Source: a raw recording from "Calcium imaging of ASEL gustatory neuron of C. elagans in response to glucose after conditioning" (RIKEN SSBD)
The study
Adult worms with the FRET calcium indicator YC2.60 in the taste neuron ASEL were kept overnight on NaCl-free plates with food, with 100 mM glucose (conditioned) or without (naive), then imaged in a microfluidic device while glucose at the nose was stepped. The collection compares naive wild type (control), conditioned wild type and conditioned unc-13(e51), a synaptic transmission mutant.

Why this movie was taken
It is one recording from the conditioned wild-type group. Three panels show the same head region: CFP (left) and YFP (middle) on one grey scale, and YFP/CFP ratio (right), from blue (1.5 or less, lower calcium) to red (3.3 or more, higher calcium), with brightness following total fluorescence. Glucose starts at 15 mM, drops to 0 mM at about frame 101 (55 s) and returns to 15 mM at about frame 201 (109 s); these frames are inferred from the protocol. 241 frames, about 0.545 s apart, 0 to 131 s; 0.4 µm per pixel. Images are background-subtracted and smoothed, without motion, bleaching or bleed-through correction. Colour at dim edges or in autofluorescent tissue is not a calcium readout. No structures are labelled.

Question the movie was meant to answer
Does the ASEL calcium signal change when glucose is removed or returned in a glucose-conditioned wild-type worm, and if so, when and in which direction?

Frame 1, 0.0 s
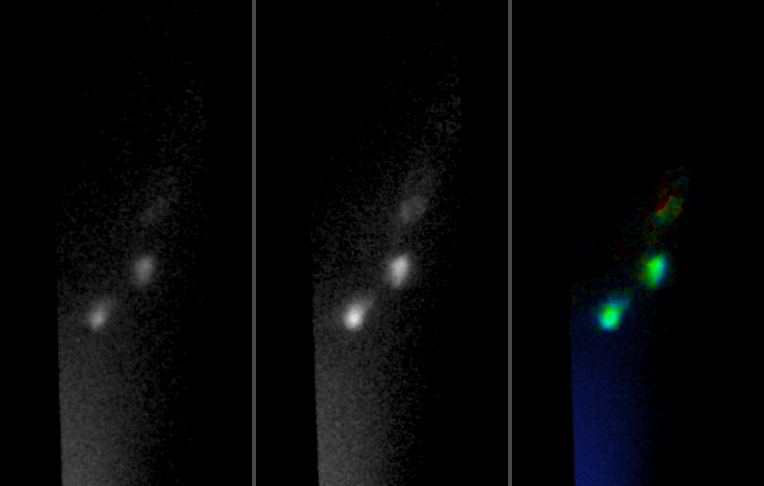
ASEL is a ciliated taste neuron in the worm's head. Its dendrite runs to the nose and samples chemicals there, while its axon passes signals to interneurons in the nerve ring. In salt sensing, ASEL is known as an ON cell: rising NaCl acts through receptor guanylyl cyclases, cGMP-gated channels and voltage-gated channels to raise calcium. How it handles glucose after a night on 100 mM is the question here. YC2.60 reports calcium because binding brings CFP and YFP into closer energy transfer, so a true rise should dim CFP while brightening YFP. Comparison with unc-13 worms asks whether any response needs synaptic input from other neurons.

The worm is now in steady 15 mM glucose. Two compact bodies carry strong CFP and YFP, with a fainter one farther along the tapering head, probably toward the nose. The rearmost has a short extension pointing forward, as a soma with a dendrite base would, but which body is ASEL cannot be settled yet. Both bright bodies have mid-scale ratios, consistent with resting calcium that leaves room to move either way, though one frame cannot show stability. The low-ratio tissue behind them is probably autofluorescent and says nothing about calcium.

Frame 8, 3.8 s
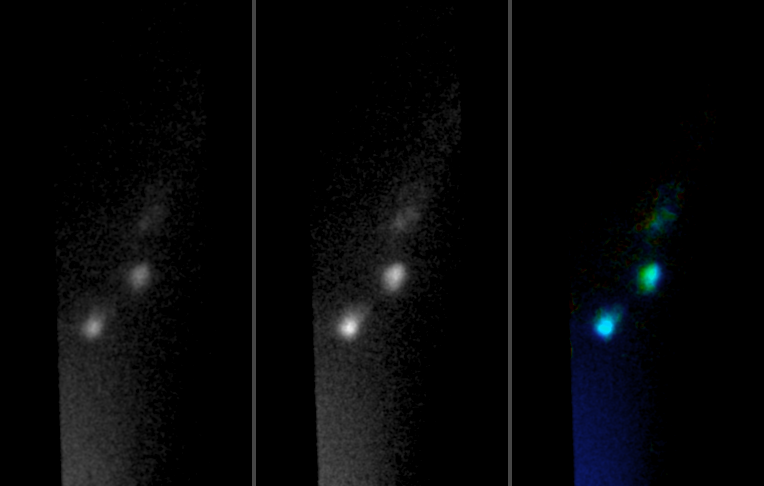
Calcium is probably falling in both bright bodies although glucose should still be steady at 15 mM, so this is a change before the stimulus and not a response to sugar. The rear body's ratio goes from 2.2 to 1.9, mostly in the first 2 s, then levels off. The body ahead falls later, from 2.3 to 2.1, and the faint foremost one also drifts down.

Calcium may be relaxing toward rest as pumps and exchangers clear a load left by handling, flow or the onset of excitation light, to which some worm neurons respond. Loss of YFP to bleaching or dark switching explains the fall less well, because YFP holds steady while CFP brightens by about 17% in the rear body and 13% in the one ahead, as weaker energy transfer predicts. The head slides about 4 µm backward meanwhile, so focus may add to the brightening. The mid-scale ratio at the start was therefore not a settled resting level; any glucose response must be judged against the later baseline.

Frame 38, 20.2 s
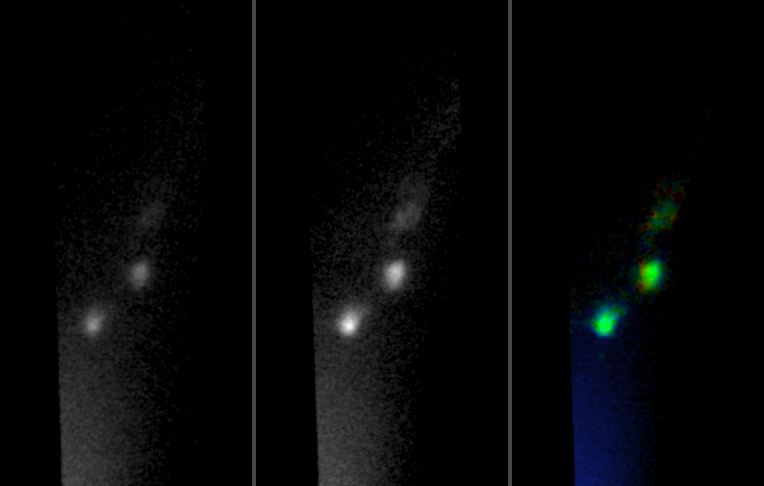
Calcium has probably risen in the labelled bodies while glucose should still be steady at 15 mM, so this is spontaneous activity or a reaction to something other than the sugar step. The ratio begins to recover by 6.6 s, then climbs quickly in both bright bodies to a high at 9.3 s (2.5 in the rear, 2.7 ahead). The rear body eases back to a level above that at 3.8 s, while the one ahead stays higher; the weak foremost body climbs too. CFP dims by about 17% as YFP rises by about 7% in the rear body, as greater energy transfer predicts.

Calcium entry through voltage-gated channels followed by partial clearance would give this shape. Shared timing could mean common input, a shared mechanical or light stimulus, or that the bodies are parts of one cell. The head shifts briefly just before the peak, so focus may contribute, but focus alone would not usually move CFP and YFP in opposite directions. The pre-stimulus baseline clearly fluctuates, so a glucose response must exceed these swings or follow the step closely.

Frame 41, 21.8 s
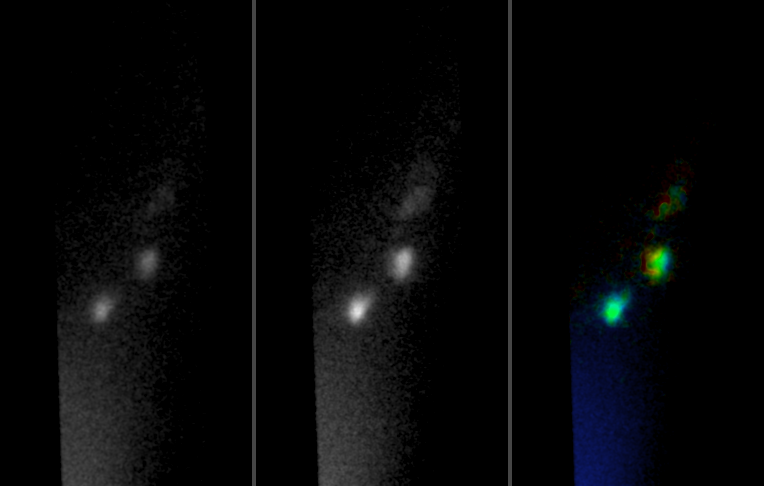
The worm is moving its head slightly within the channel, and neither bright neuron shows a clear calcium event. All three labelled bodies shift together toward the nose, barely at first and mostly after 20.7 s, as expected if body-wall muscle pushes or bends the whole head. Glucose should still be steady at 15 mM.

The rear body's ratio slips a little during the movement. A small calcium decline is possible, but without a clear opposite change in CFP and YFP, a focus change is just as likely. The body ahead looks higher and more even at 20.7 s, then becomes high along one flank and low along the other. Calcium diffusing through such a small soma would be unlikely to sustain that divide, so channel misalignment during motion or overlap with another cell is more plausible. This also makes its earlier one-sided fall at 3.8 s weaker evidence of a calcium change. A later glucose response would be most convincing when the head is still.

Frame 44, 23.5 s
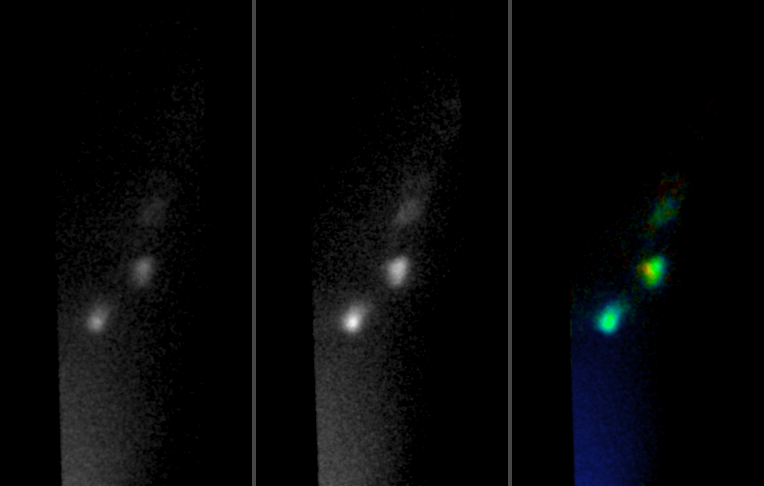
The worm draws its head back, reversing the earlier nose-ward shift, and the labelled neurons show no clear calcium event. All three bodies barely move at first, then slide rearward together, mostly after 22.4 s, so they are being carried by the head, probably by body-wall muscle relaxing or contracting. Glucose should still be steady at 15 mM.

The rear body's ratio rises slightly, then is back near its starting level by 23.5 s. Without a clear opposite change in CFP and YFP, this small swing more likely reflects focus than calcium entry and clearance. In the body ahead, the high-ratio flank fades, the soma looks more even at 22.9 s, and a weaker high patch then returns on the same side. A real calcium gradient would be unlikely to switch this way. Because the same side is high during movement in both directions, a simple lag between channels now fits less well than fixed misalignment, focus or an overlapping cell.

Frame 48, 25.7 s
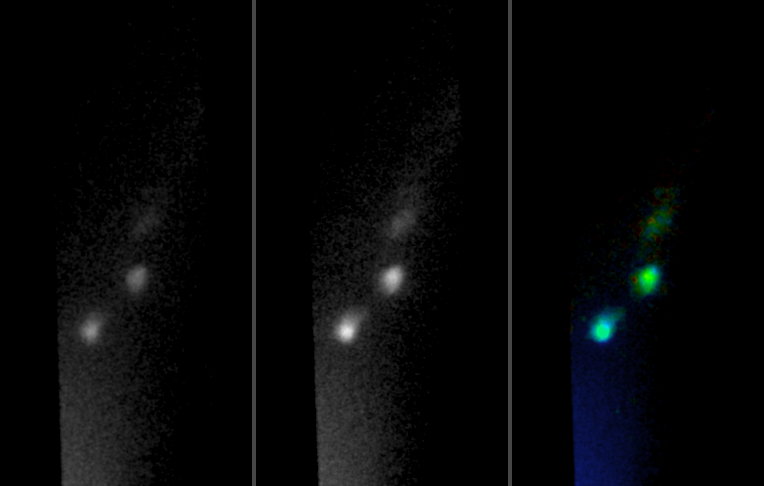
The worm keeps easing its head backward, and its labelled neurons still show no clear calcium event while glucose should be steady at 15 mM. All three bodies move rearward together in small, fairly even steps and keep their spacing, so they are being carried by the head, probably by slow muscle contraction or relaxation.

The rear body's ratio wavers and ends slightly lower, but CFP and YFP show no convincing opposite change. In the body ahead, the high-ratio flank disappears at 24.0 s, partly returns at 24.6 s, then fades again, leaving the soma's core mid-scale. YC2.60 binds calcium tightly and is known to release it slowly, so a calcium signal reversing from one half-second frame to the next is unlikely. Motion or focus remains the better explanation, and fixed channel misalignment alone now fits less well because the patch comes and goes. Both neurons are probably near a resting level, with motion setting the size of the background fluctuations.

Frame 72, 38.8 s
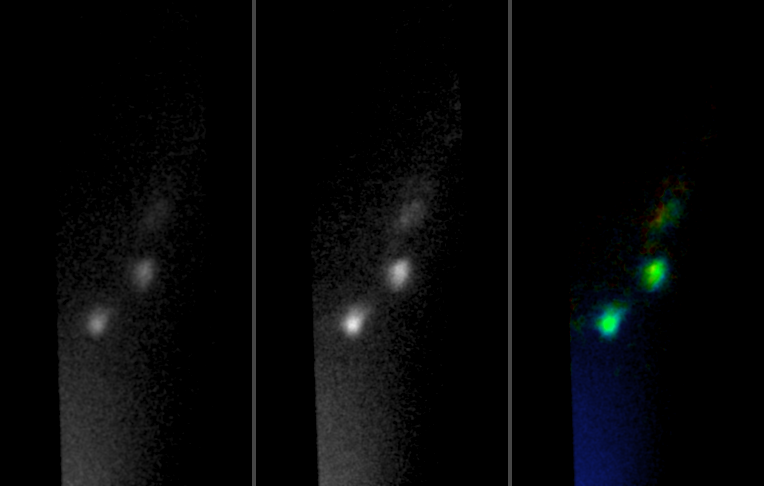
Calcium probably dips slightly and recovers in the rear labelled body while glucose should still be steady at 15 mM, so this is not a response to the sugar step. Its ratio sinks from about 2.2 to 2.0 between 26 and 28.4 s as the head finishes easing back, regains about 2.2 by 30.6 s, then only wavers until a small uptick at 38.8 s. The recovery comes before the head's main nose-ward move, between 32.2 and 34.4 s, and survives it, so motion alone explains it poorly.

CFP dims by about 9% across the recovery while YFP holds, as a small calcium rise predicts; mild depolarisation letting in slightly more calcium than pumps remove would be enough. The body ahead dips and recovers by less than 0.15, so a shared change is uncertain. My earlier suggestion that both were near rest was premature, because the rear one's baseline is still wandering before glucose removal.

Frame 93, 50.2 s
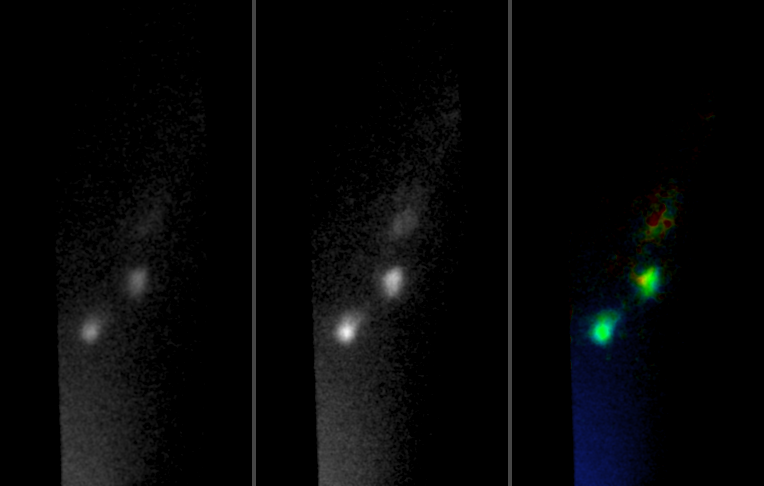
Calcium probably rises and falls twice in the labelled bodies before glucose removal, which is due in about 5 s, and neither rise lasts. The rear body's ratio is up to about 2.45 from 40 to 41.5 s, sinks to 2.1 by 44-46 s, climbs to about 2.6 from 48 to 49 s and is back near 2.3 by 50.2 s. The body ahead rises and falls with it, and so does the weak foremost one.

CFP dims by about 12% into the second rise while YFP brightens by about 6%, and the ratio of the autofluorescent tissue behind does not move. That fits brief calcium entry better than a change in focus or illumination. The head is almost still during the first rise, though it moves around the second. Shared input, electrical coupling, or bodies that belong to one cell could make them fluctuate together.

These are spontaneous events of roughly 0.3-0.5 ratio units lasting a few seconds. A glucose response must be larger or outlast them.

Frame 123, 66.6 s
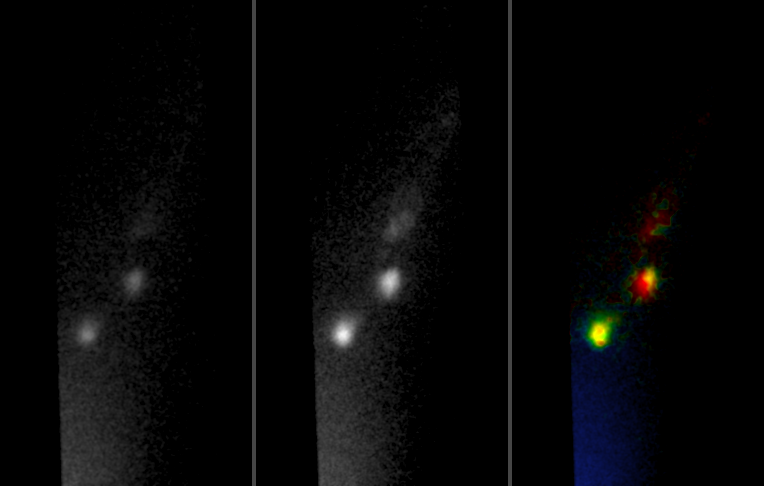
Calcium rises strongly in both bright labelled bodies as glucose is removed, the first change here that outlasts the earlier swings. Both ratios are flat to 54.6 s, step up together by 55.1 s, are half-way by about 56 s and reach the top by 57-58 s: about 2.2 to 3.1 in the rear body and 2.5 to 3.5 in the one ahead. Both then ease only slightly by 66.6 s. CFP dims by about 20% as YFP brightens by 11-14%, the tissue behind does not change, and the head is almost still at the onset, so increased energy transfer explains this better than motion. The faint foremost body climbs at the same moment.

Glucose withdrawal probably depolarises the labelled cell or cells and opens voltage-gated calcium channels, and drive then continues. If one body is ASEL, this is an OFF response, opposite to its known direction for salt (PMC6401061). The shared rise could reflect sensing by several cells, synaptic or electrical coupling, or parts of one cell; unc-13 worms would help test the synaptic route. The step time is inferred, but the rise starts within one frame of it.

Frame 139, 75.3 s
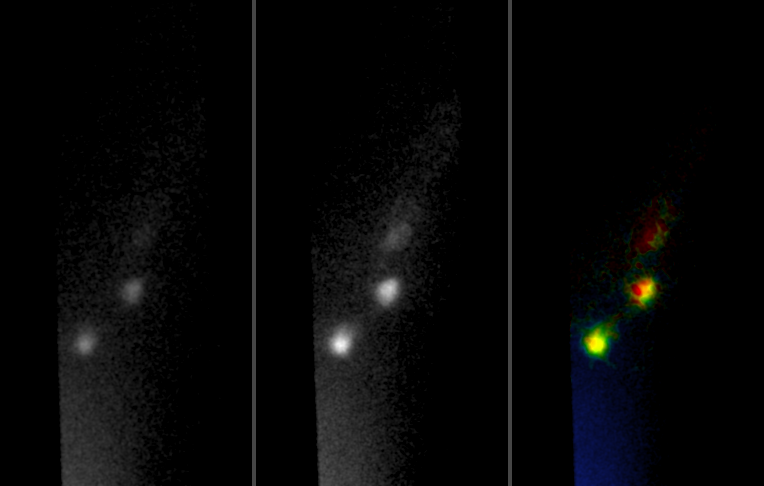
Calcium stays raised in both bright labelled bodies while glucose should be absent. The rear body holds a steady ratio near 3.0, with swings of under 0.2, so its signal is neither falling nor climbing again. The body ahead stays near 3.3-3.4 to about 71 s and then eases by roughly 0.2 to 75.3 s, a small part of the rise of about 1.0 it made when glucose was removed.

A level held this long means calcium entry is keeping pace with pumps and exchangers, probably through sustained depolarisation. The indicator's ratio fell within a few seconds after the small pre-stimulus rises, so slow calcium release from YC2.60 cannot by itself hold the signal up now. The brief nose-ward head lurch at 69.3 s, quickly reversed, dims CFP and YFP together and leaves the rear ratio unchanged, so it is a focus effect. The little easing in the body ahead could be partial clearance or focus.

The persistence strengthens the OFF-type response reading, but which body is ASEL remains unsettled.

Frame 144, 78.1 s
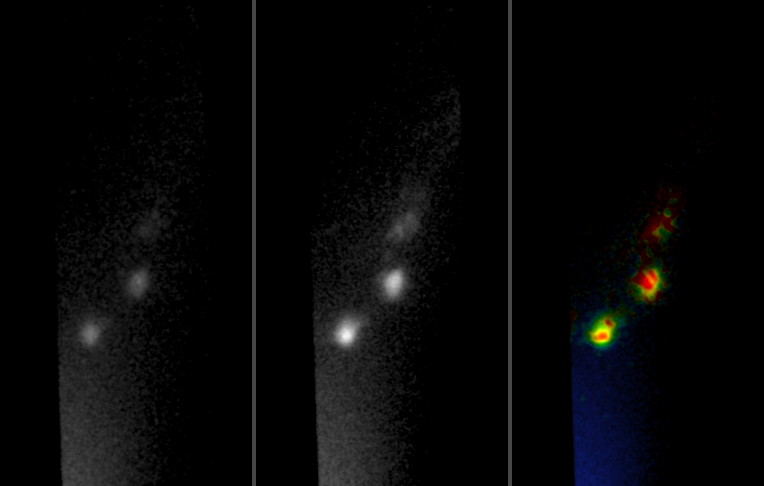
Calcium stays high in both bright labelled bodies about 20 s after glucose removal, continuing the plateau. The ratio of the body ahead regains its small earlier loss, from about 3.0 to 3.3 by 78.1 s, and the rear body stays at 2.9-3.0.

Sustained depolarisation probably keeps calcium entry balanced against pumping. Fresh entry is not needed to explain the small gain, because YFP does not brighten and all three bodies creep about 4 µm nose-ward together as the head moves. Focus or channel misalignment could therefore produce it, and probably also the high spot at the rear body's forward edge, which is too dim to show dendritic calcium.

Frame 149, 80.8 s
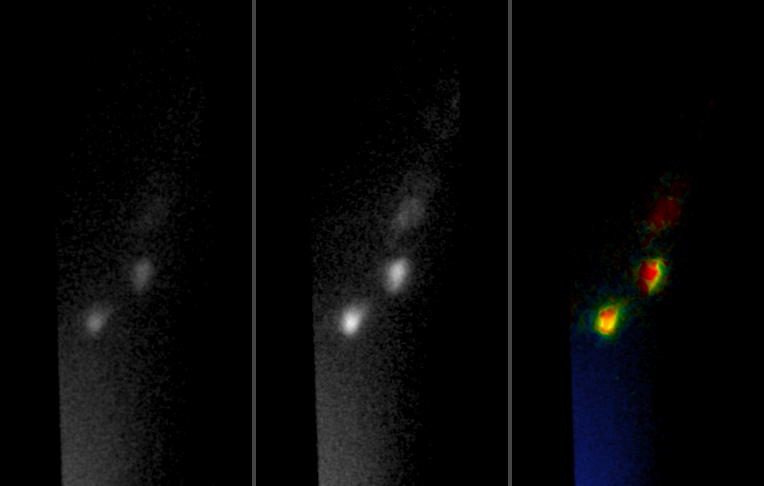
Calcium stays raised in both bright labelled bodies about 25 s after glucose removal, with no clear new entry or clearance. The rear body's ratio holds at 3.0-3.1 and the one ahead at about 3.2-3.3. This supports the plateau reading: continuing depolarisation is probably balancing calcium entry against pumping.

The head creeps nose-ward and then shifts faster between 80.2 and 80.8 s, carrying all three bodies together, probably through body-wall muscle activity. CFP and YFP dim together in that last shift and the ratio hardly changes, as blur or focus would do, so motion probably also makes the high-versus-low flank divide in the body ahead. The high spot at the rear body's forward edge grows briefly, then is gone by 79.1 s, which further weakens it as dendritic calcium. Whether the plateau ends when glucose returns, due near 109 s, will be a useful test of its dependence on the sugar.

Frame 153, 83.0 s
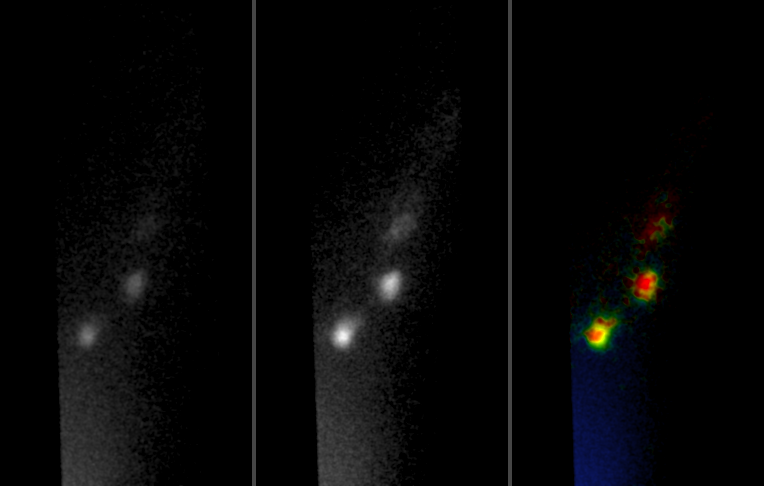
Calcium stays raised in both bright labelled bodies about 28 s after glucose removal, with no new entry or clearance. The rear body's mean ratio stays at 3.0 throughout, so the changing size of its high-ratio core is a matter of focus and not of calcium. The body ahead stays near 3.1-3.3 while its high patch shifts from one flank to a more central core by 83.0 s. Continuing calcium entry probably still matches removal.

The worm holds its head nearly still until about 81.9 s, then draws it back by about 5 µm, carrying all three bodies rearward together and reversing the last nose-ward shift. The high patch at the rear body's forward edge reappears from 81.9 s. Its return to the same place could mark the dendrite base or an overlapping process, but it is dim and strengthens as the head moves, so it is still not reliable evidence of dendritic calcium.

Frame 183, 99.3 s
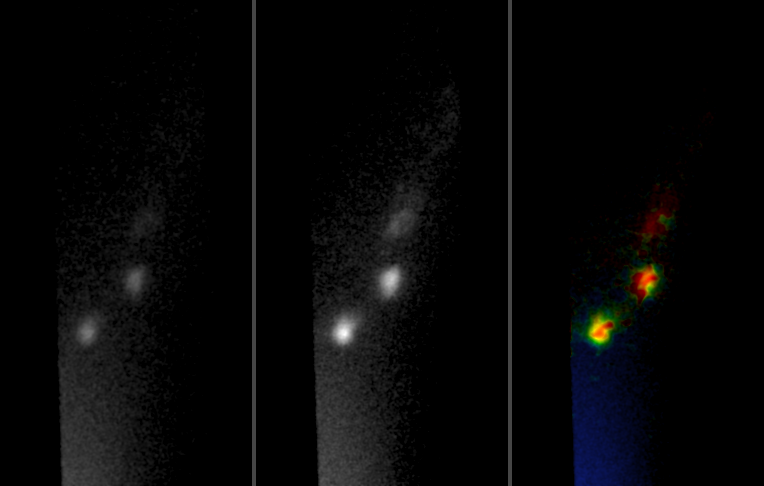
Calcium stays high in both bright labelled bodies 30-45 s after glucose removal. The rear body's ratio averages 3.0 and the one ahead 3.3, almost unchanged since the plateau formed. The rear body touches 2.8 for a moment at 88.4 s and is back near 3.0 by 90.6 s; the body ahead dips slightly in the same frame.

That dip is under a quarter of the rise at removal. CFP brightens by only about 6% with no matching loss of YFP, and the head is near its rearmost position, so focus is at least as likely as a brief weakening of calcium entry. The rear body's background also contains low-ratio autofluorescence, which makes small focus changes show more there than ahead.

A plateau lasting this long points to sustained depolarisation with little adaptation while glucose is absent. The small pre-stimulus swings are not obvious now, either because drive is steady or because the indicator is near its ceiling. Both bodies remain elevated about 10 s before glucose is due to return.

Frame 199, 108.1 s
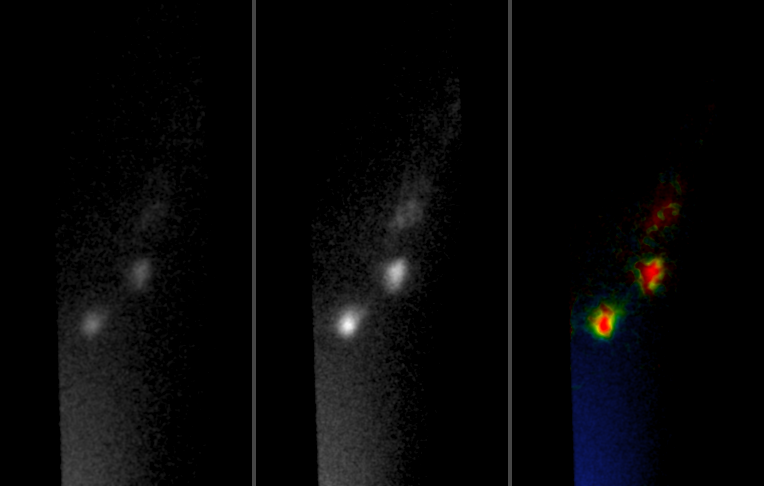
Calcium holds its plateau in both bright labelled bodies and then probably gains a little just before glucose is due to return. The rear body's ratio slips only to 2.8-2.9 between 102.6 and 103.7 s, still well above its level in glucose, then climbs to about 3.3 by 108.1 s. The body ahead gains about 0.2-0.3 over the same seconds.

CFP dims by about 14% in the rear soma from its low point to 108.1 s while YFP holds, as a modest increase in calcium would predict. A small renewal of depolarisation could open more voltage-gated channels. The head drifts slowly nose-ward during the climb, so focus may exaggerate it. The gain takes the rear body back only to about the height first reached after glucose removal.

On the inferred timing it begins a few seconds before glucose returns, so it is not a response to that step. It means that the coming test starts from slightly above the plateau.

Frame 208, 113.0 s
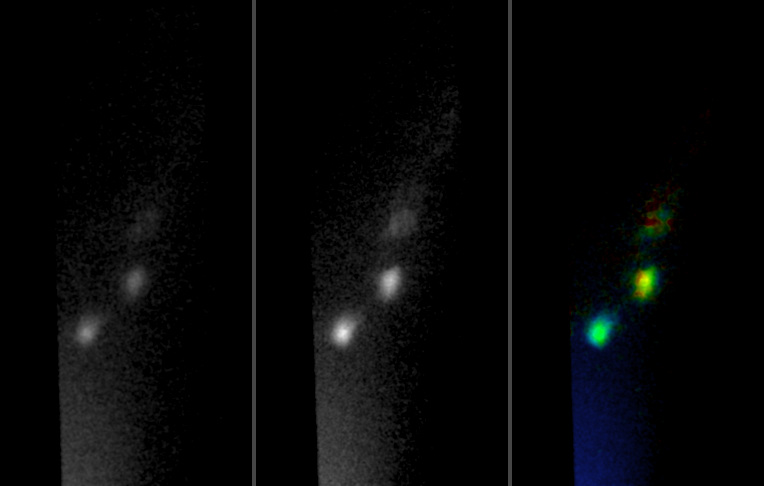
Calcium falls strongly in both bright labelled bodies at the inferred return of glucose, the opposite of the change at removal. The rear body's ratio starts down by 109.7 s, drops fastest between 109.7 and 112.4 s, and goes from 3.3 to 2.3 by 113.0 s, back within its range in glucose before removal. The body ahead holds to 109.7 s, then declines more slowly, from 3.4 to 2.7. The weak foremost body falls too.

CFP in the rear soma brightens by nearly 30% while YFP dims by about 10%, as a true calcium fall predicts. The head is almost still during the first part of the drop and slides rearward mainly after 111.9 s, so motion explains little of it.

Returning glucose probably hyperpolarises the labelled cell or cells or removes their depolarising drive, closing voltage-gated channels while pumps clear calcium. Ending a plateau of about 50 s within a frame or two of the step supports an OFF-type response if one body is ASEL. The rear body was slightly above its plateau beforehand, but it has now fallen far below it.

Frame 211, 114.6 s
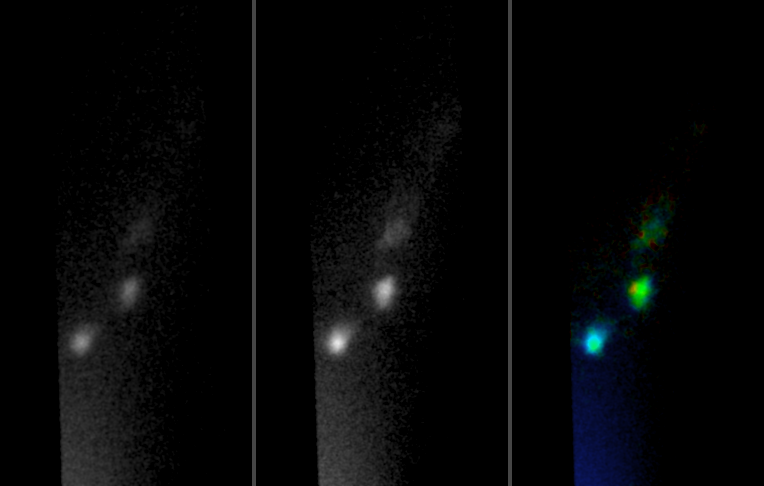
Calcium keeps falling in both bright labelled bodies about 5 s after the inferred return of glucose. The rear body's ratio goes from 2.3 to 2.1, below its average in glucose before removal, while the body ahead follows with a lag, from 2.7 to about 2.5, except for a small high patch on its usual flank. The rear decline is slower than between 109.7 and 112.4 s, as expected if calcium entry has largely shut off and pumps and exchangers are clearing what remains.

CFP in the rear body brightens by about 8% as YFP dims by about 2%, so energy transfer is still weakening, though less dramatically than before. The worm slides its head rearward throughout, so focus may add to this part. The fall is shared and has now undone the whole rise at glucose removal in the rear body, which strengthens the reading that glucose return ends the activity. Whether the low level lasts is still open.

